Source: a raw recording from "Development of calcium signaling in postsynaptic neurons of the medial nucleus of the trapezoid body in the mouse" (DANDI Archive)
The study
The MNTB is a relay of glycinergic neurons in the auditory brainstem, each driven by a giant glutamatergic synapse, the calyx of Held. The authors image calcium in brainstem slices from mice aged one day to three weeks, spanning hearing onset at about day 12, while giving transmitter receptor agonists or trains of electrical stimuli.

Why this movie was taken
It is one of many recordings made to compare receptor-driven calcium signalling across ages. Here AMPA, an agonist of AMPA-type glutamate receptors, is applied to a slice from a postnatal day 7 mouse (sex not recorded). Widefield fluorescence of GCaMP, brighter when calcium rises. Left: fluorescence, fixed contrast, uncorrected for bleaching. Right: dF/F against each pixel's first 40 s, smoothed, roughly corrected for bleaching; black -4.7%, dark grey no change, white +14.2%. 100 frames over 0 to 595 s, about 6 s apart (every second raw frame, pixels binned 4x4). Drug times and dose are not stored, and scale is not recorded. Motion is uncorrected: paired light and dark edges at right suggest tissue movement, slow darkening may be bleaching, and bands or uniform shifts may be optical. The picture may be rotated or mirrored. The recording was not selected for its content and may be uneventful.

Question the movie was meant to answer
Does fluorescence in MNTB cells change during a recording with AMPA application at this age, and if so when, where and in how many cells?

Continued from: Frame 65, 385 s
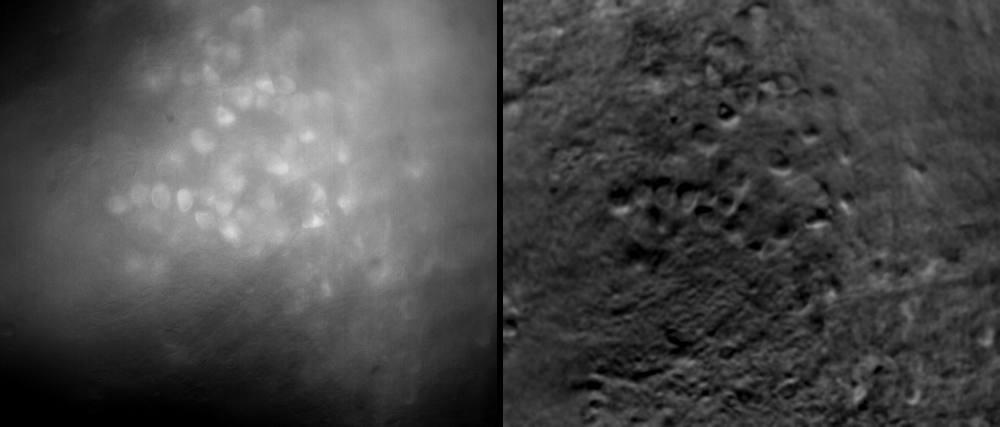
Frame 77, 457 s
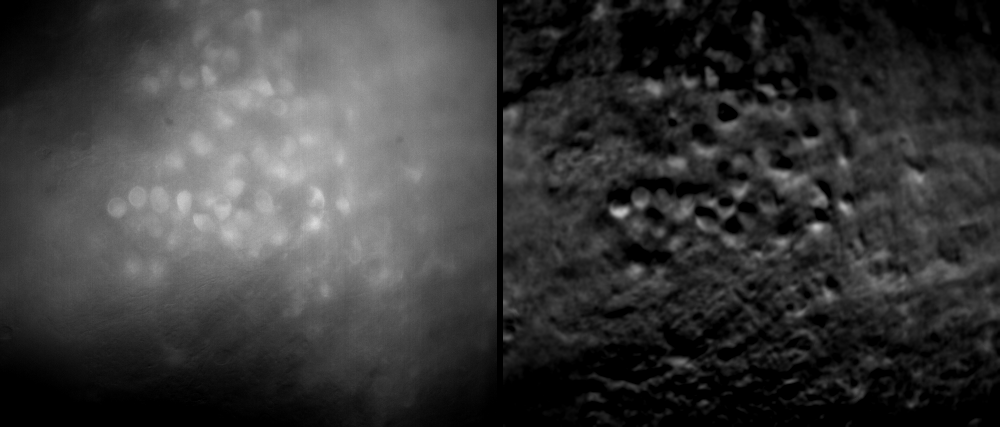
The principal neurons show no coordinated calcium rise between 385 and 457 s; instead, the slice keeps moving, bringing a different layer of the nucleus into focus. The sideways part is steady, about a tenth of a soma diameter per minute. Somata at the tapering end gain sharp outlines, and a small ring-shaped cell body emerges near the cluster's upper edge, while several formerly bright central and upper somata dim or blur. Calcium entry should not sharpen cell borders, and the many strong dark-light pairs among neighbouring cells fit displacement better than opposite calcium changes.

The rings are probably focal sections through cells whose nuclei exclude GCaMP, though a small rise in the emerging cell cannot be excluded. Drift or tissue swelling could drive the movement. It now looks less like the return towards the starting plane I inferred at 361 s than movement past it.

The outlying cells lose most of their light patches, although at least one keeps a light flank. This is consistent with recovery, but refocusing could do it too. The dark bands at 457 s are optical.

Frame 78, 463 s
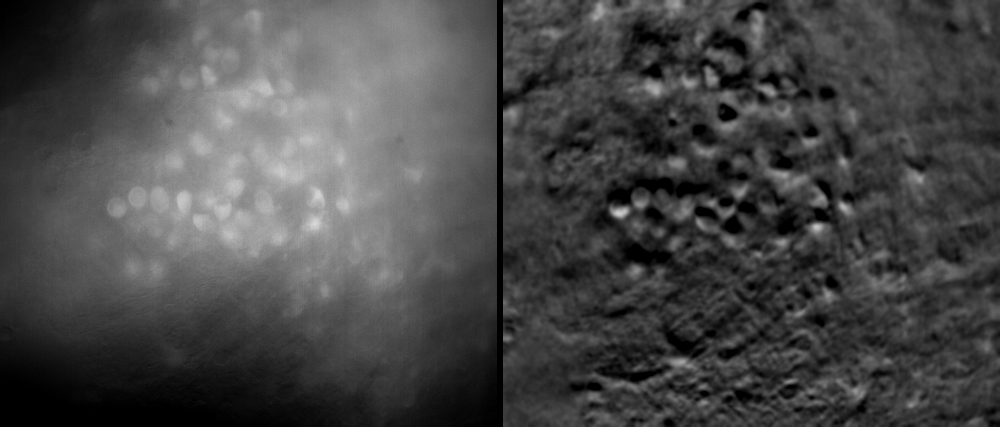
The cells show no visible change in calcium between 457 and 463 s. The upper and lower tissue lightens together, including nearly cell-free areas, while the middle of the field changes little. This is the optical band lifting, not a renewed AMPA response, which should raise somata above the tissue around them.

The principal neurons keep the same dark-light flanks; the slow drift continues, but 6 s is too short for it to show. The small ring-shaped cell near the cluster's upper edge keeps its outline and nearly the same contrast against its surroundings. That stability fits a cell brought into focus, though a steady, slightly raised calcium level cannot be excluded.

The outlying cell with a light flank has a dark partner on the opposite side, which makes displacement likelier than uncleared calcium. No neuron is newly recruited.

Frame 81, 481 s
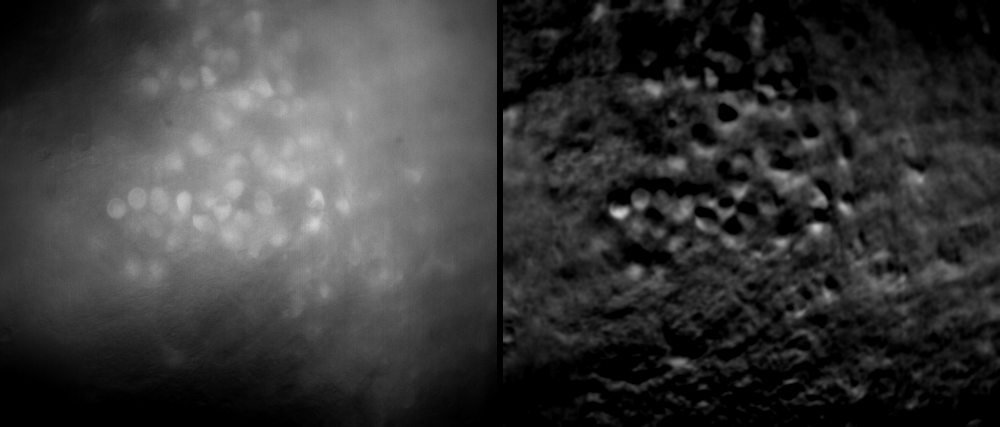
One principal neuron shows a small calcium rise between 463 and 481 s, while the others stay as they were. A blurred soma at the cluster's upper edge, beside the neuron that was active earlier, begins to brighten at about 475 s and stands roughly 1.5% further above its surroundings by 481 s, after a minute of slow dimming. So quick a reversal is hard to explain by steady drift, so spontaneous calcium entry or store release is likely. A bright soma in the row at the tapering end may be starting to rise too.

At 481 s the upper and lower parts of the field dim within one 6 s step, through somata, neuropil and nearly cell-free tissue alike, while the middle holds its level better. Calcium clearance would not follow such bands across unrelated tissue, so this is optical.

Most principal neurons keep their dark-light flanks as the slice goes on drifting at the same slow pace. The small ring-shaped cell near the upper edge and the outlying cell with paired flanks are also little changed. With so few cells involved, there is no sign of a renewed AMPA response.

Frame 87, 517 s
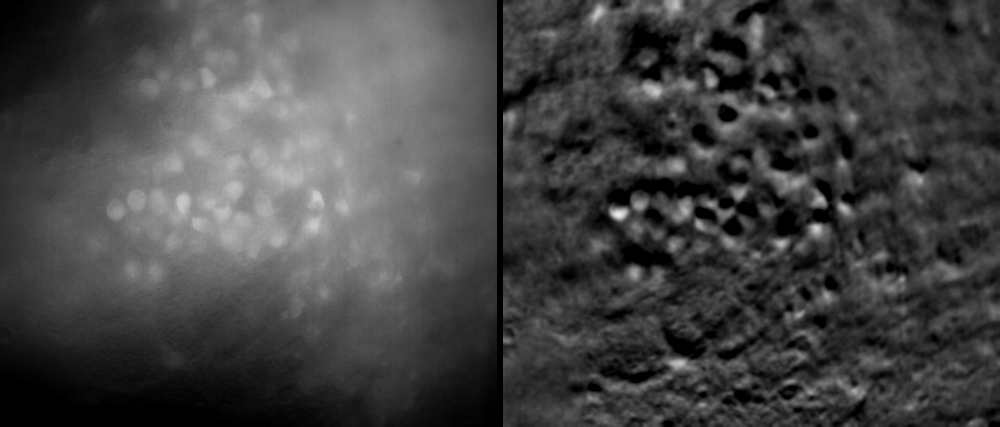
Two principal neurons brighten and fade between 481 and 517 s, each separately from its neighbours. The upper-edge soma that began rising at 475 s peaks at about 487 s and has lost most of its rise by 517 s. A bright soma in the row at the tapering end rises more slowly, peaks at about 499–505 s and then declines. The first has the quick rise and slower fall of a calcium transient; the second could be calcium or passage through best focus. Because they are staggered and few, spontaneous activity or store release is likelier than a second AMPA response.

The upper and lower tissue lightens by 487 s, darkens again at 499 s and recovers by 505 s, with somata, neuropil and nearly cell-free areas moving together, so this is optical.

The other principal neurons hold the same dark bodies and light flanks, and the outlying cell beside the cluster keeps its dark-light pair, while the slice drifts on steadily. Several somata remain dark without an obvious light partner. Loss of focus or bleaching probably explains them, though lower resting calcium cannot be excluded.

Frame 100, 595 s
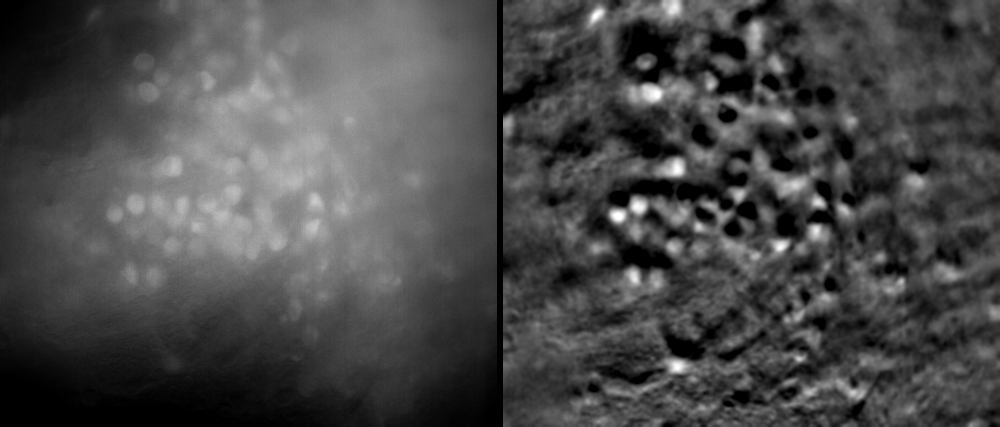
Several neurons brighten between 517 and 595 s, most slowly as the slice goes on drifting and refocusing, but a few quickly enough to suggest calcium. Cell bodies near the cluster's upper edge become more distinct, one as a ring, while dark partners persist and other somata blur, which fits continued movement in depth.

One soma above the row at the tapering end is the best calcium candidate: after a slow climb it brightens abruptly between 565 and 577 s, by nearly 3% above its surroundings, peaks near 583 s and eases by 595 s. The drift keeps its pace over these seconds, so spontaneous calcium entry or store release is likelier than refocusing. The second soma at the tapering end also quickens its rise after about 553 s and peaks near 589 s, and one at the lower border does so more weakly. Because these begin together, a change of focal plane may contribute.

The recording ends without a cluster-wide response. The best evidence for AMPA-driven calcium remains the rise at 156–180 s in the tissue and cells beside the cluster; drift may have hidden small responses elsewhere.

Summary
MNTB principal neurons normally turn glutamate from the calyx of Held into glycinergic inhibition. Bath AMPA should depolarise them directly, opening voltage-gated calcium channels, before pumps and exchangers restore calcium. Here about 40 neurons began near rest, and many dimmed from about 54 s as the slice moved in depth. One upper-edge neuron brightened alone at 114–126 s. Between 156 and 180 s, GCaMP rose by nearly 10% in the tissue beside the cluster, with at least five cells there rising above it, while the far side gained about 2%. The excess fell by half by 210 s, then declined slowly. In the cluster, the upper-edge neuron rose by 180 s, a central soma at 162–168 s and again near 198 s, and a lower-border soma briefly at 162 s. The upper-edge neuron rose again at 240 s and from 276 to about 319 s.

Around 361 s the slice returned towards its starting focus, then moved past it, drifting steadily by about a tenth of a soma diameter per minute. A few neurons brightened singly or in small groups after 475 s, most clearly near 487 and 577 s.

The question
Largely answered. Fluorescence rises from 156–162 s, peaks at about 174–186 s, and then declines, mainly as a diffuse signal outside the cluster plus at least five distinct cells of unknown type. The outlying rings came into focus before the rise, but they brightened with the diffuse tissue while the slice barely moved, so refocusing does not explain it. Three principal neurons among about 40 changed near that time, only one for long, and it was active beforehand. Drug times are not stored, but two other postnatal day 7 recordings labelled AMPA (one with uncertain drug and age) brighten mainly outside their clusters from about 144 s, and recordings at days 14 and 21 rise between 144 and 180 s. AMPA is therefore the likeliest cause, though without a vehicle recording this is not proven. No cluster-wide response is seen, although drift could hide small ones; in one day 14 recording many somata brighten clearly.

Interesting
1. The strongest response lies outside the cluster and stops sharply at its border. Dendrites, axons, glia or other neurons there may be more sensitive or express more GCaMP. High confidence in the location, low in the cell type. Identify the cells by staining, and apply AMPA with and without an AMPA-receptor antagonist, a blocker of GluA2-lacking receptors or sodium-channel block.

2. The upper-edge neuron brightens repeatedly (114–126, 180, 240 and 276–319 s), beginning before the main rise. It could be intermittently firing, releasing stored calcium or unhealthy. High confidence in repeated calcium rises, low in cause. Record from such cells while imaging, then block sodium channels or deplete stores.

3. The slice moves before, during and after the response. Prolonged receptor activation can swell neural tissue, but movement begins first, so mechanical or perfusion drift is likelier. High confidence in movement, low in a biological cause. Compare three-dimensional volumes during vehicle, AMPA, and AMPA plus antagonist.

